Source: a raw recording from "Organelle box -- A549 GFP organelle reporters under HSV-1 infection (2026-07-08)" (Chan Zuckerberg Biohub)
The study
Live A549 human lung adenocarcinoma cells, each well carrying one GFP-tagged organelle marker, were filmed uninfected or infected with mCherry-tagged herpes simplex virus 1 (HSV-1) at MOI 3. The collection appears meant for comparing organelles and cells with and without infection; the record states no specific aim. With this marker there are 18 uninfected and 32 infected fields.

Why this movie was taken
It is one uninfected control field, not chosen for what it shows. Four panels show the same field: top left, GFP-PEX3 (peroxisomes); top right, label-free phase, one plane, reconstructed from brightfield; bottom left, the viral mCherry channel, one plane; bottom right, Hoechst (DNA), one plane. Seven frames, at 0, 3, 6, 9, 12, 15 and 18 h after virus was added to the infected wells (none was added here). Spinning-disk confocal, 0.351 µm per pixel. GFP is a maximum projection that may not span the cells' whole depth. Fluorescence is shown with gamma 0.7 and fixed contrast; the brightest parts can saturate. Bleaching, drift and focus are uncorrected, and cells can move, divide or detach unseen between frames.

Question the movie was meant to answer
Without virus, what do the peroxisome signal, nuclei, cell shape and mCherry channel look like over 18 h, and does anything change?

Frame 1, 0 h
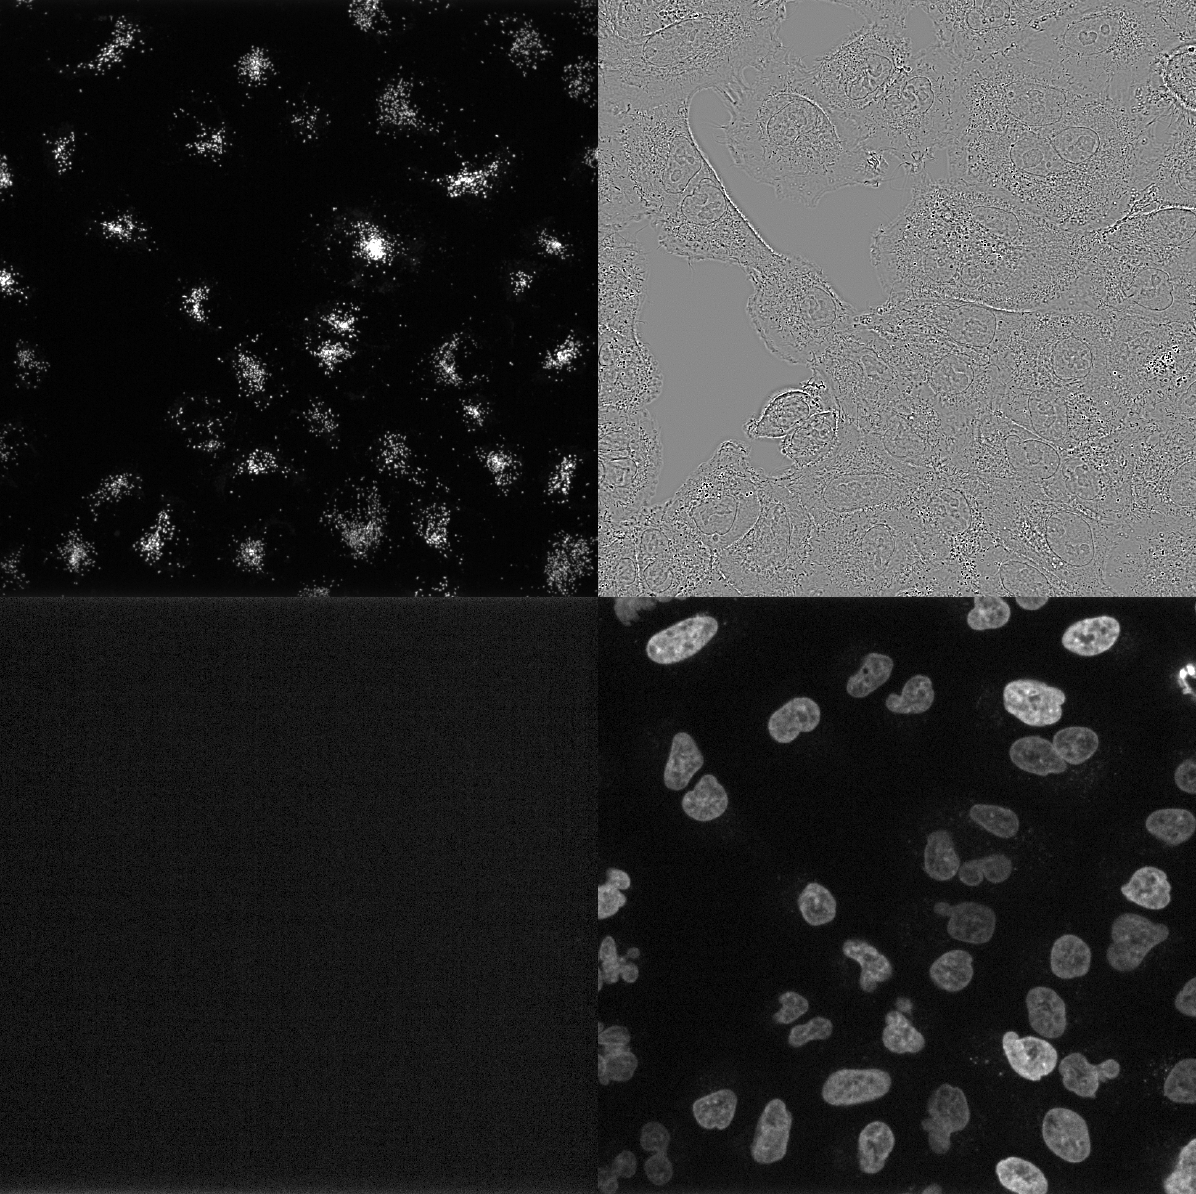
These A549 cells are an uninfected epithelial baseline for judging what HSV-1 does to peroxisomes. Peroxisomes oxidise very-long-chain fatty acids, handle hydrogen peroxide, help make ether lipids and support antiviral signalling through MAVS. PEX3 sits in their membrane and receives PEX19 carrying new membrane proteins, so GFP-PEX3 marks the organelles themselves, not their enzyme activity.

The cells are attached and mostly in interphase, forming a patchy sheet whose flattened margins border bare substrate. Each holds many separate peroxisomal puncta, usually concentrated beside the nucleus and thinning outward. This fits microtubule-based positioning near the centrosome, although microtubules are not labelled. GFP intensity differs between cells, probably through unequal expression as well as peroxisome number and cell thickness.

Hoechst shows textured chromatin with dark, probably nucleolar, gaps. Several nuclei are lobed or carry small buds, so irregular nuclei exist here without virus and cannot by themselves indicate infection. Two small, neighbouring nuclei in compact cells beside the gap are probably recently divided daughters. A rounded cell cut by the right edge has very bright, curved condensed chromatin, fibres like retraction fibres at its margin and peroxisomes scattered through its cytoplasm, so mitosis is likelier than death. The mCherry channel contains only background, as expected without virus.

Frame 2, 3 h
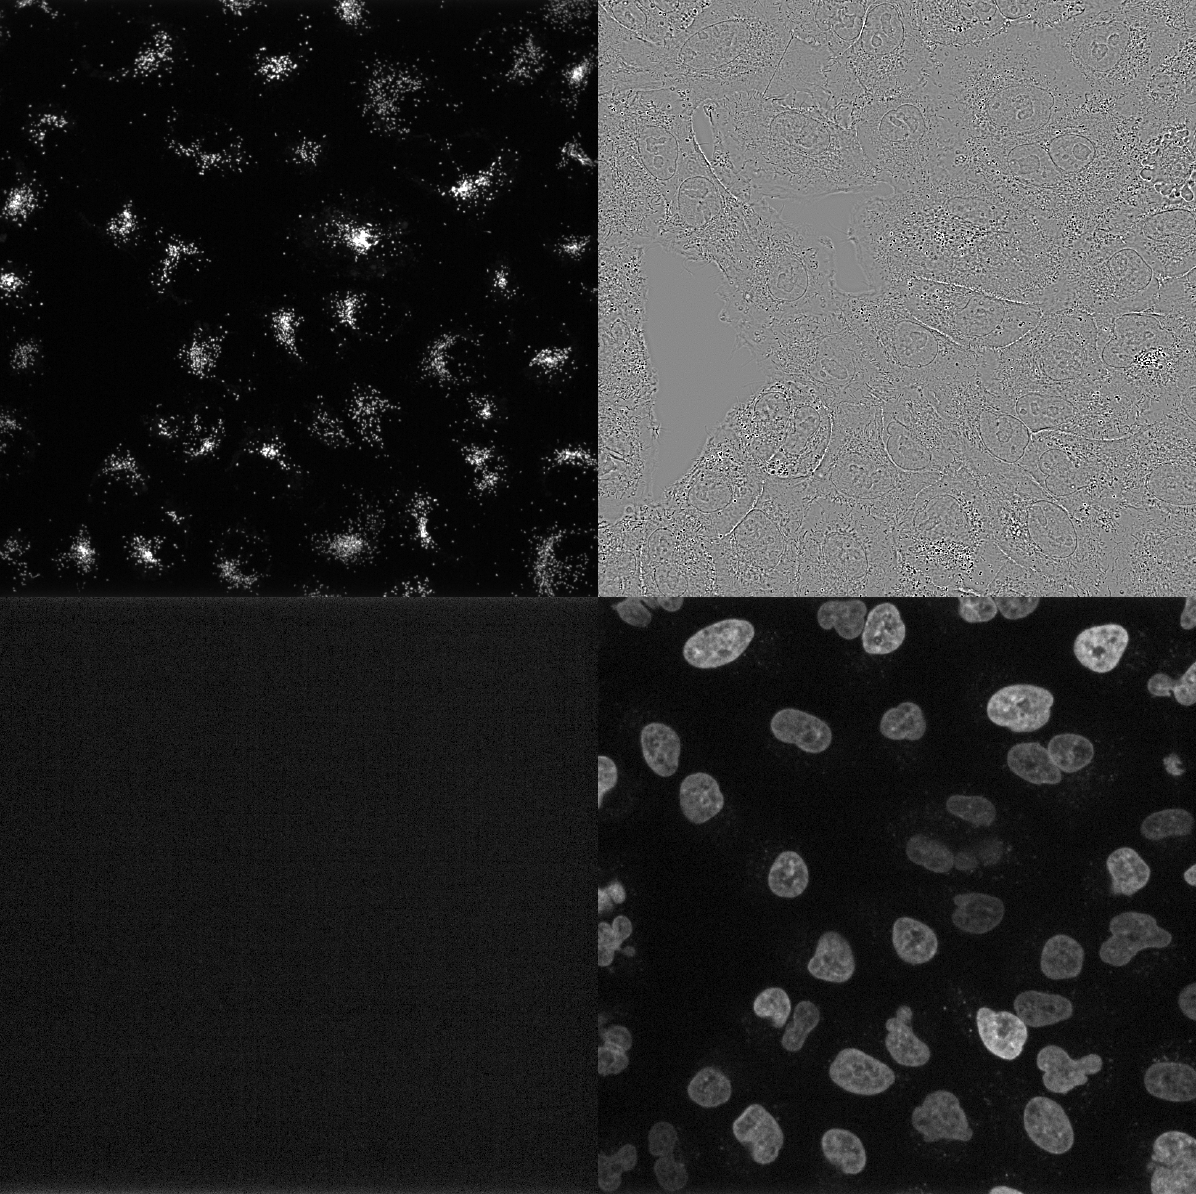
The epithelial cells are spreading and migrating into the bare substrate, roughly halving the uncovered area in 3 h. The upper arm of the gap has mostly filled, leaving a small pocket and the larger opening to its left. Broad, thin margins now cover the closed area, as expected if actin-driven lamellipodia pull cells toward free space, though actin is unlabelled.

The two compact cells beside the gap have flattened and widened, and their nuclei are larger. This supports, without proving, the idea that they were daughters respreading after mitosis.

At the right edge, the rounded 0 h cell has been replaced by flat cytoplasm with lobed or paired interphase nuclei and a bright peroxisome cluster, which fits completed division. About 30 µm below, where an interphase nucleus lay, a different cell has rounded and blistered around a small, compact chromatin mass. Apoptosis would explain this, but so would the surface blebbing of a cell leaving mitosis with its other half out of view; its peroxisomes are still present as puncta.

Elsewhere peroxisomes remain discrete, and their perinuclear clusters move and reshape with their cells. Lobed nuclei persist, while some smooth out or lose an apparent bud, perhaps through rotation out of the single plane. mCherry stays at background.

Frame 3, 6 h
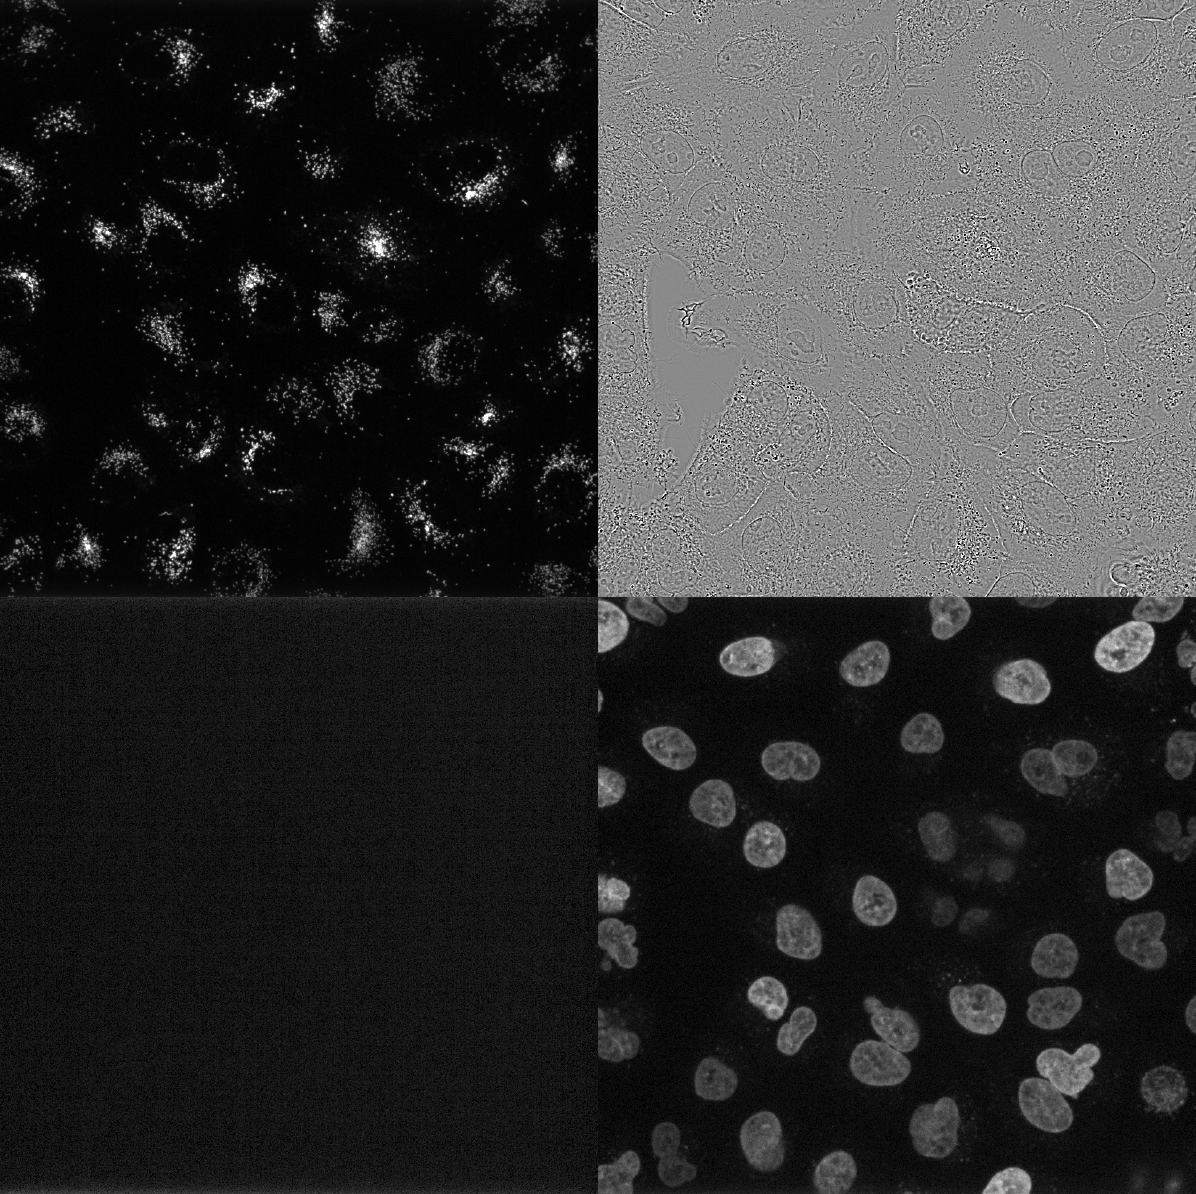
The epithelial cells continue to close the gap: the small upper pocket is now covered and the larger opening has shrunk to a narrow wedge. One cell moving in from the open side's right margin keeps its peroxisome cluster between its nucleus and the free edge. That would fit a centrosome and microtubule array oriented toward the direction of travel, though neither is labelled.

The cells are probably also proliferating. Near the centre, two small, dim nuclei lie in a compact, sharply bordered area where there was one larger nucleus, with a peroxisome cluster on either side. Division with inheritance of peroxisomes by both daughters is likely, but mitosis was not seen and these nuclei are out of focus. At the bottom edge near the right corner, where a large bright nucleus lay, a cell has rounded and blebbed around two blurred chromatin masses about 12 µm apart, with its peroxisomes scattered: probably late mitosis above the imaged plane. Nearby, a rounder nucleus with coarse, speckled chromatin may be entering prophase; peroxisomes ring it.

Where the blistered cell stood at the right edge there is now a flat cell with a full-sized interphase nucleus and a compact peroxisome cluster. Either that cell respread after mitosis, or it died and a neighbour took its place. Peroxisomes elsewhere remain punctate, and mCherry stays at background.

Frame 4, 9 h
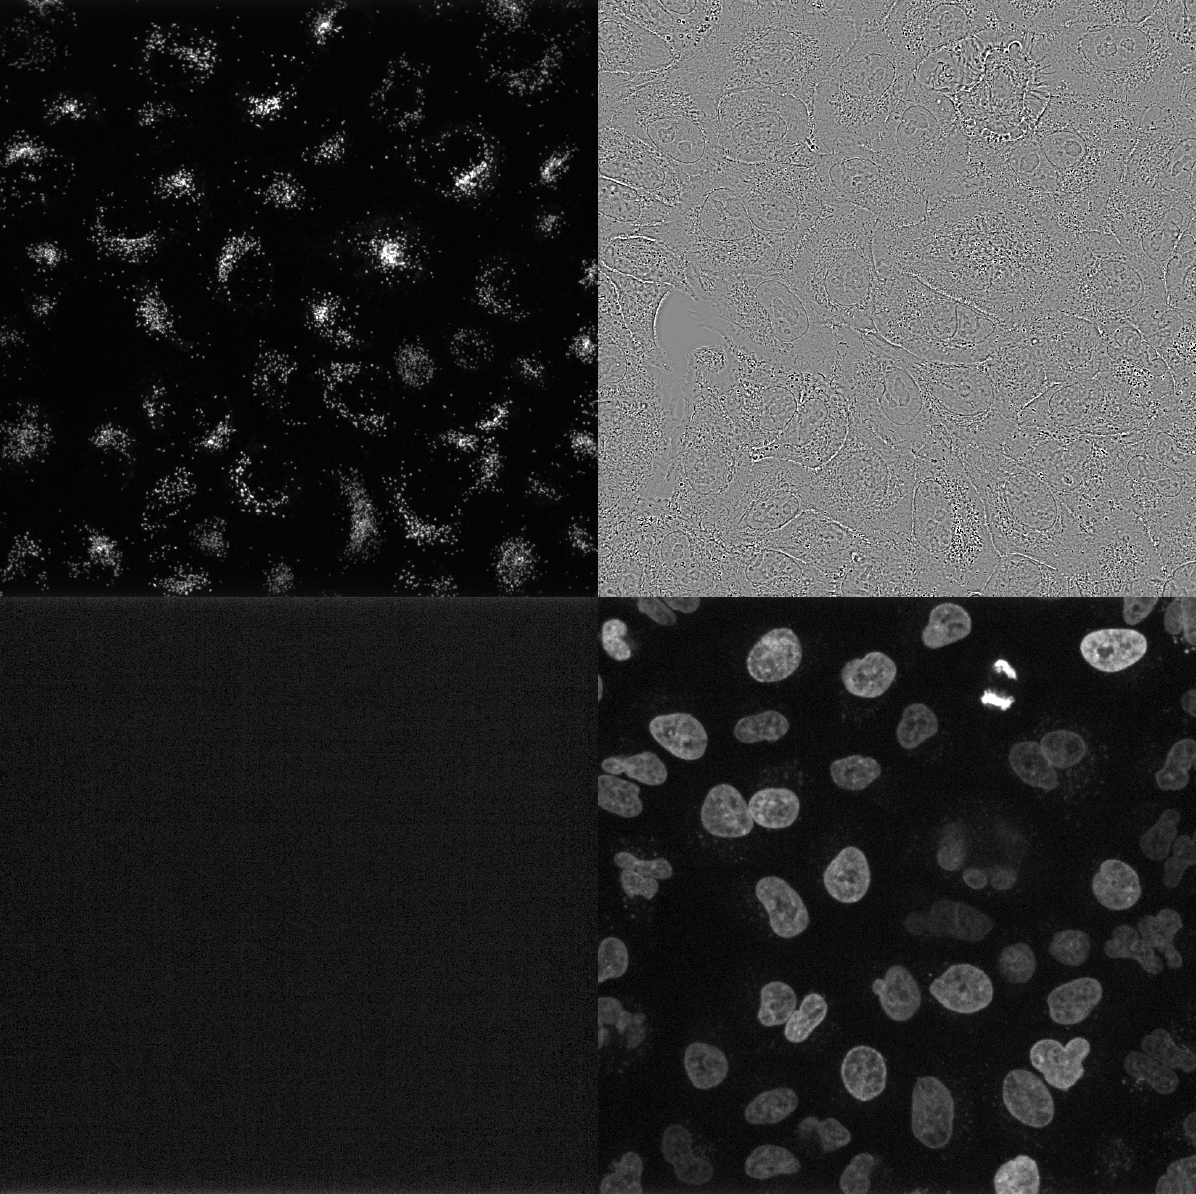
One epithelial cell is now in anaphase, the first unambiguous chromosome separation here: two compact chromosome plates face each other in the upper right, where an oval interphase nucleus lay at 6 h. The cell has rounded, leaving radial processes that look like retraction fibres holding it to the substrate. Its peroxisomes are scattered as puncta around the periphery rather than gathered beside a nucleus, probably because the interphase microtubule array has become a spindle; dispersal would help both daughters inherit some. In HEK293 and HeLa cells, by contrast, peroxisomes cluster at the spindle poles (PMC2633614), an arrangement not evident here.

Right of centre, two small, round nuclei have replaced one larger nucleus, each with its own peroxisomes, so another division probably finished unseen. The two dim nuclei that lay apart near the centre at 6 h now press together, with a fine line dividing them inside one flattened outline, and their peroxisomes gather mainly on one side. They may share a cell, as after failed cytokinesis, although two tightly apposed daughters cannot be excluded. The prophase candidate's fate is unclear.

A large central cell keeps several nuclei around one dense peroxisome focus, suggesting multinucleation without virus. Migrating cells have narrowed the gap to a small opening and sliver, while mCherry remains at background.

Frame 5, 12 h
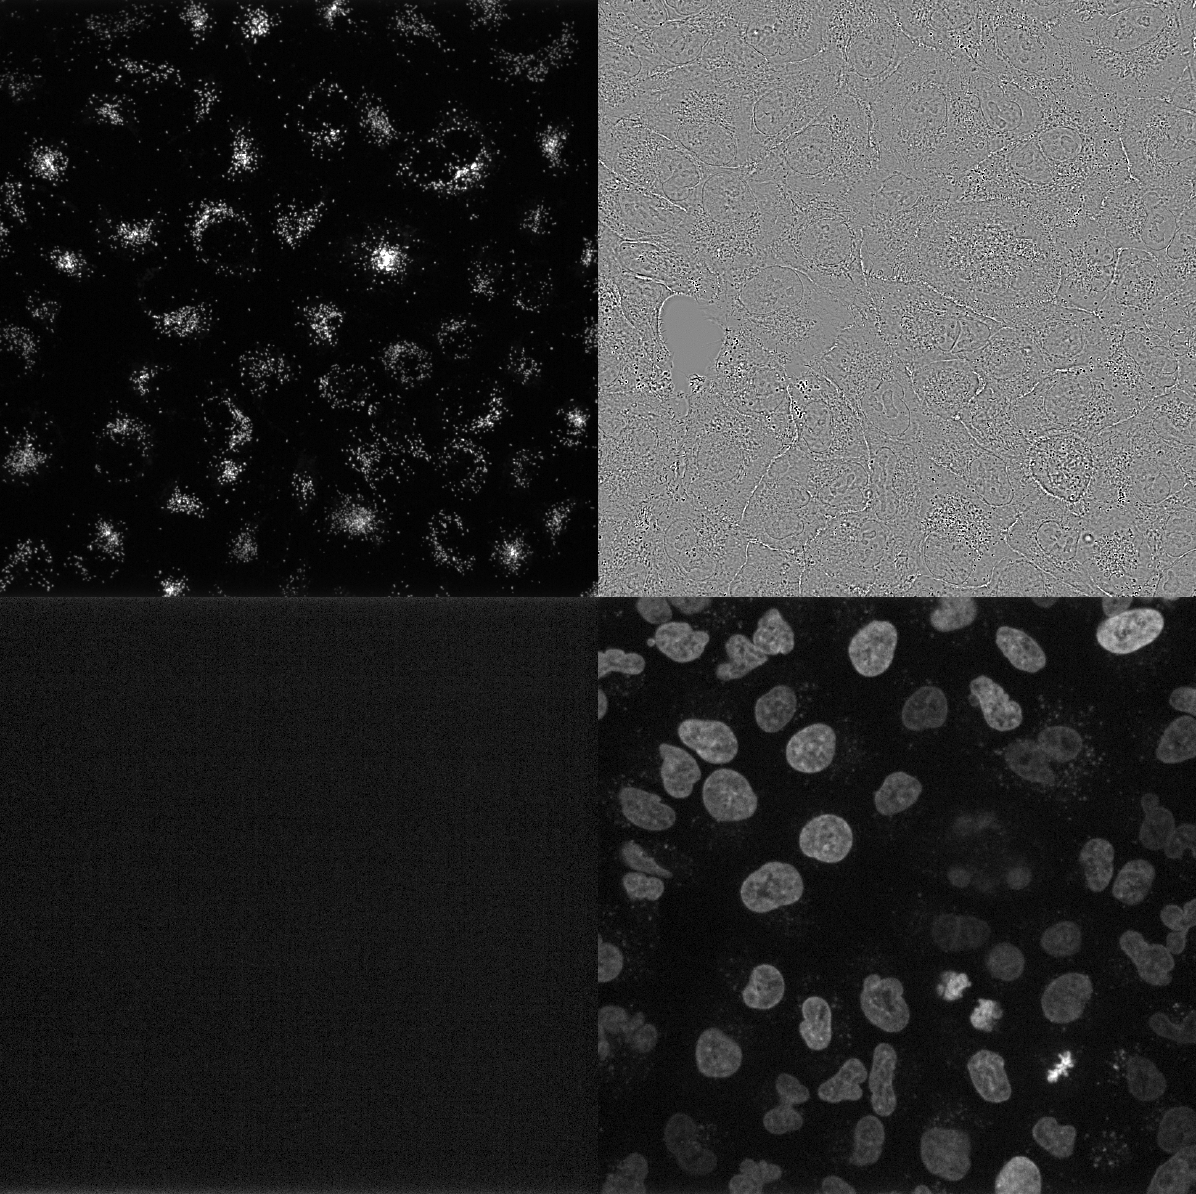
Division continues without virus, and its stages now show how peroxisomes are passed on. The two nuclei where the 9 h anaphase cell lay are probably its daughters: chromatin is decondensed, and peroxisomes cluster again beside them, consistent with rebuilt interphase microtubules. One of these nuclei is lobed.

Right of centre, two bright, ragged chromatin masses have replaced one large nucleus, fitting telophase, with puncta loosely spread around both. At the lower right, a rounded cell holds a compact chromosome plate with protruding arms, in late prometaphase or metaphase, and its peroxisomes are scattered around the chromosomes. It sits where a heart-shaped nucleus lay at 9 h, so a lobed nucleus probably did not prevent mitotic entry.

The gap's lower sliver has closed, but its upper opening, now rounder, keeps nearly the same area (about 490 µm², against about 540 µm² at 9 h). Its margins have advanced on one side and drawn back on another, so net closure there has almost stalled. Cytoplasmic Hoechst specks have become more numerous across the field, perhaps dye in lysosomes. The multinucleated cell keeps its dense peroxisome focus, and mCherry remains background.

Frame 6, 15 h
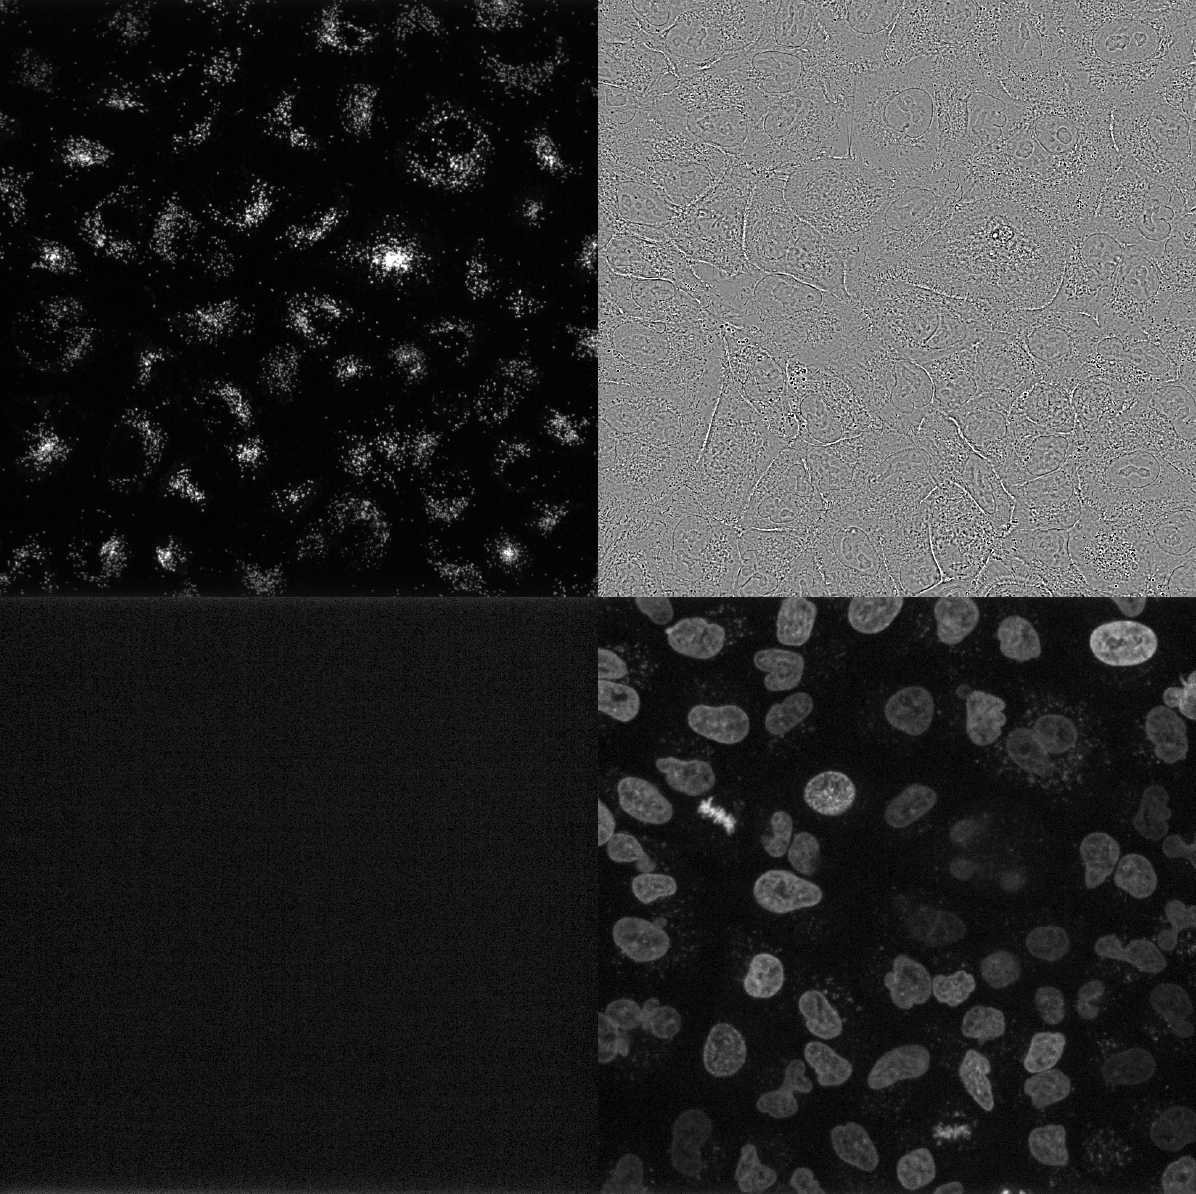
The epithelial cells have almost sealed the gap: margins now cover the opening that had barely shrunk up to 12 h, so that pause was temporary.

Division continues. The 12 h telophase pair has become two small, decondensed, crinkled nuclei, so some irregular nuclei arise straight from mitotic exit. The cell with the chromosome plate at the lower right has been replaced by two adjacent nuclei, completing division within 3 h. Left of centre, two smaller nuclei with separate peroxisome clusters lie close to where one large nucleus was, probably another division that began and ended between frames. Two new metaphase plates have formed, left of centre and near the bottom. The lower cell had a compact peroxisome focus in interphase and now has puncta spread widely, strong support for dispersal at mitosis, probably as interphase microtubules reorganise into a spindle. Near the centre, a rounded nucleus with coarsely speckled chromatin fits prophase; its peroxisomes still form a crescent beside it, suggesting dispersal comes later.

The multinucleated cell's peroxisome focus is brighter, beside newly prominent vesicles, perhaps vacuoles or lysosomes. mCherry remains background.

